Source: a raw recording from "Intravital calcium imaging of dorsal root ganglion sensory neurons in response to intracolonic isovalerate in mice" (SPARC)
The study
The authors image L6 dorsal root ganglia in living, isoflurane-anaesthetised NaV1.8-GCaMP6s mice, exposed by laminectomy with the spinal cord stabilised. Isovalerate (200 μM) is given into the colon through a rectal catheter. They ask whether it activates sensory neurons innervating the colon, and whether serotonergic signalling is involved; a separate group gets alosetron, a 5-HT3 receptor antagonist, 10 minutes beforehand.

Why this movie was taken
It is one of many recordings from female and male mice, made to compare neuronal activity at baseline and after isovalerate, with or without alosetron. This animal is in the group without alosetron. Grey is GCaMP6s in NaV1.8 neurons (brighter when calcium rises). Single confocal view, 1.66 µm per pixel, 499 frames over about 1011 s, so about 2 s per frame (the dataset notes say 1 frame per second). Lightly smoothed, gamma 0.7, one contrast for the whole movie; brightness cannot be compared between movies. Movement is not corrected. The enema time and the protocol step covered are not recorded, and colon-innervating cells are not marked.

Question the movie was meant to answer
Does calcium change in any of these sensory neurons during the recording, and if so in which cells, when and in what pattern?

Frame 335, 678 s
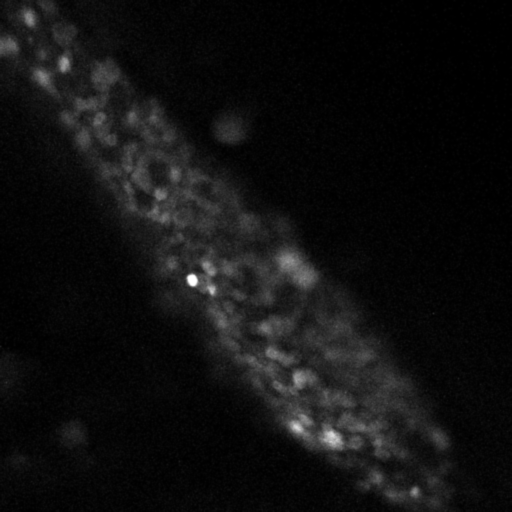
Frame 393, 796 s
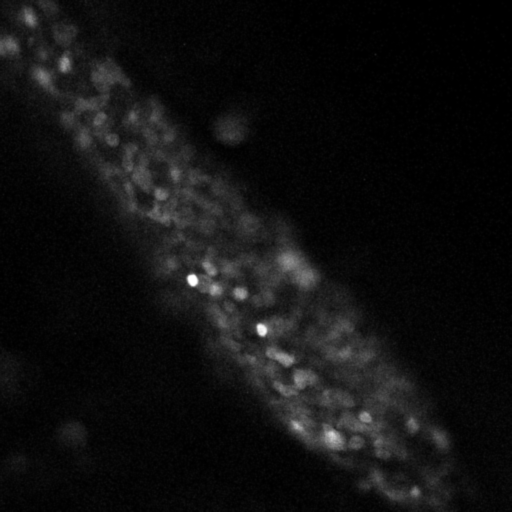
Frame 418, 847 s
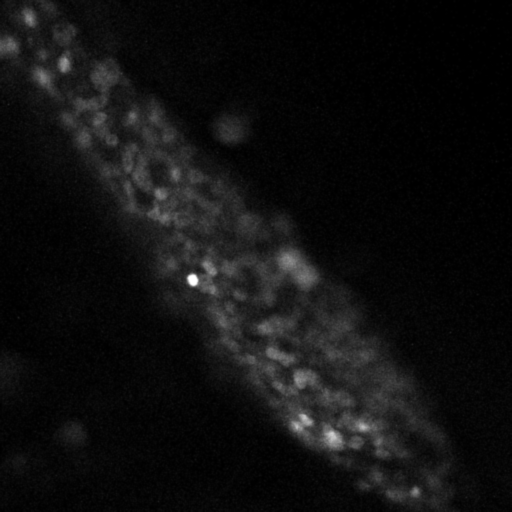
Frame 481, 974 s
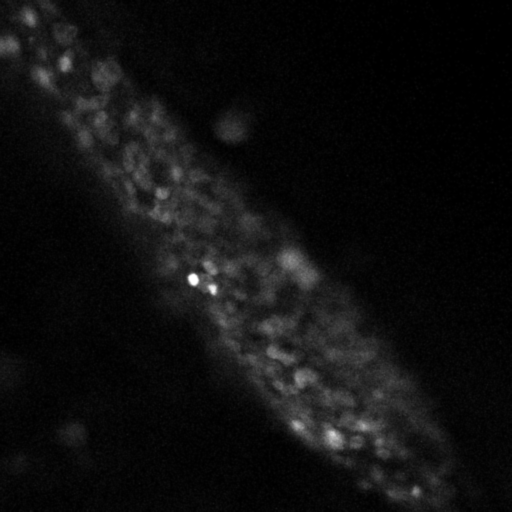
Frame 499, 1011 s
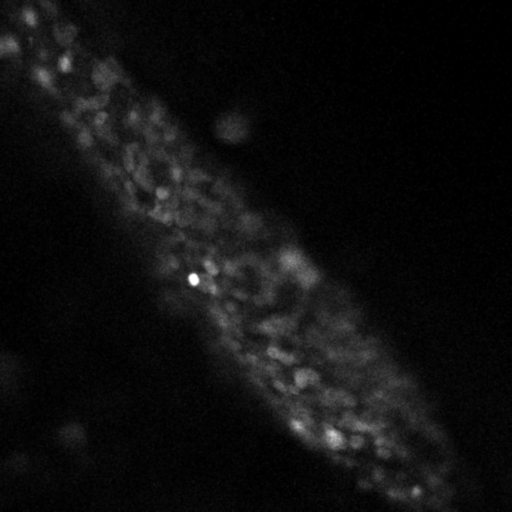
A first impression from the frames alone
One abrupt multi-neuron recruitment at 796 s, with a second joint rise about 15 s later. Seen: at least five somata over more than 300 µm rise in one two-second frame, and the mid-ganglion soma comes to rival the saturated marginal neuron and is still bright at 808 s. Some rise again at 810–812 s. The tissue does not jump or change sharpness. No other event in the movie matches it. Inference: a brief, strong shared sensory event such as a colonic contraction, enema distension or a bolus of mucosal serotonin. Most of the ganglion stays unchanged, which argues against a whole-body artefact. It is the best candidate here for a visceral stimulus, but the enema time is unknown.

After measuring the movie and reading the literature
Scattered sensory neurons light up together, repeatedly
In one anaesthetised mouse's L6 sensory ganglion, 13 of 58 measured spots on nerve cells brightened within about 5 seconds near 796 s, and at least three of a scattered five-spot core had already brightened together ten times earlier; what drives them was not measured.

What caused the event cannot be tested with these files: there is no enema log, vehicle control, pressure trace or colon label. What can be tested is whether cells fired together, and they did.

Near 796 s, 13 of 58 measured ROIs rise within about 5 s. Size-weighted synchrony far exceeds that from shuffled traces and survives removal of neighbouring ROIs and the saturated neuron's surroundings. By onset count alone it is only somewhat larger than two earlier peaks. Recruitment is staged over several frames, not one. The second rise at about 810 s is real, smaller and mostly in other cells.

The event is not isolated. A core of five scattered ROIs co-fires at ten earlier peaks from about 205 s: at least three of five each time, four or more at seven, all five at three. Those peaks were chosen from core cells, so the independent evidence is the split-half test: all seven core pairs found in the first half stay correlated in later frames before 796 s. Against it, 11 of 19 chosen pairs do not hold, the later part contains only about three core events, and no core event follows 796 s.

The simplest reading is a shared peripheral input, recurring for part of the recording. L6 holds nearly all lumbosacral colorectal afferents in mouse (PMC6513768), so colon, bladder or pelvic floor is plausible, but this is inference. Earlier co-firing argues against 796 s being simply the first enema effect. Tissue movement is not raised across core events, although about 0.2 px accompanies the 796 s event and one other is also above the 95th percentile; a body-movement origin stays open.

Could processing have made it? This is a single plane with no projection. Light smoothing mixes only close neighbours. Gamma and 8-bit clipping make amplitudes approximate, and the flat tops of the brightest cells may be clipping; the binary test does not depend on this. Two-second frames hide faster order. ROIs were chosen by their transients in this same movie, so fractions refer to active ROIs, not all neurons; the shuffles keep each trace intact.

Three of five other movies exceed their own 99% level, one marginally and one with jitter; the clearest is an alosetron-treated male. Two alosetron females do not. Nothing here supports or refutes serotonin.

The nearest paper opened, PMC12140901, reports clustered firing of adjacent neurons after nerve injury and none in sham mice. What remains new is a dispersed co-active core in one L6 ganglion without reported nerve injury: modest, and mainly a caution that active cells may not be independent units. The probable source paper was unavailable.

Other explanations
1. One-off enema distension or serotonin bolus at 796 s (about 15%). For: uniquely large; 3 ROIs, (219,288), (365,415), (254,274), are weak or silent elsewhere (max 0.81, 0.51, 0.20); no core event follows. Against: the core co-fired earlier; rise rate does not increase afterwards (1.9 per frame early, 1.3 before, 1.0 after). Enema time unknown.
2. Somatic, breathing, gasp or catheter stimulus (about 18%). For: L6 is mixed; about 0.2 px tissue shift just after 393 and 0.26 px at event 209 (95th percentile 0.22), so 2 of 11 core events sit at or above the 95th percentile in some region. Against: across the 11 events motion is not raised (p 0.21-0.38). Movement away from the ganglion was not measured.
3. Intraganglionic coupling or vessel-triggered clustered firing (about 5%). Against: dispersed cells, and PMC12140901 never saw clusters in sham mice. Vessels were not visible, so untested.
4. Artefact or chance for the whole event (about 2%). Against: checks. Chance inclusion of individual frequently active cells is likely. Axial motion cannot be measured in one plane, but would not give selective somata with 10-20 s decays among unchanged neighbours.

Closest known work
Nearest: PMC12140901 (opened). In vivo DRG imaging under isoflurane: groups of neurons fire together sporadically after nerve injury. Same: spontaneous co-activation. Differs: injured nerve, adjacent cells, tied to vessel movement, never seen in sham mice. Left as new here: a dispersed five-ROI core co-active in a ganglion with no reported nerve injury (laminectomy only), in one animal.
PMC6513768 (opened): ex vivo GCaMP6f, 791 colorectal afferents, 90.8% in L6, responding to distension or shear. Same: a gut stimulus drives many L6 somata. Differs: applied stimulus; no spontaneous ensemble in the passages read.
PMC11017743 (opened): spontaneous GCaMP6s transients in L4 DRG; passages read treat single cells, not synchrony.
PMC13257258 (opened): review; activity fractions only.
PMC5106201, PMC7991386: abstracts only, not opened.

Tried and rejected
Frame displacement, focus jump, brightness step or duplicate frame as the cause of 796 s: rejected; the movie's one real displacement (frames 318-323, about 0.9 px) has no synchronous event. Plain registration suggested lower-ganglion motion at frames 201 and 250; it was not prominent with active somata masked, so I infer intensity bias. Regular rhythm: only weak. 11 of 19 first-half pairs, including all those with (365,415), did not hold and are not counted as core. The first parallel run on other movies crashed and was redone.

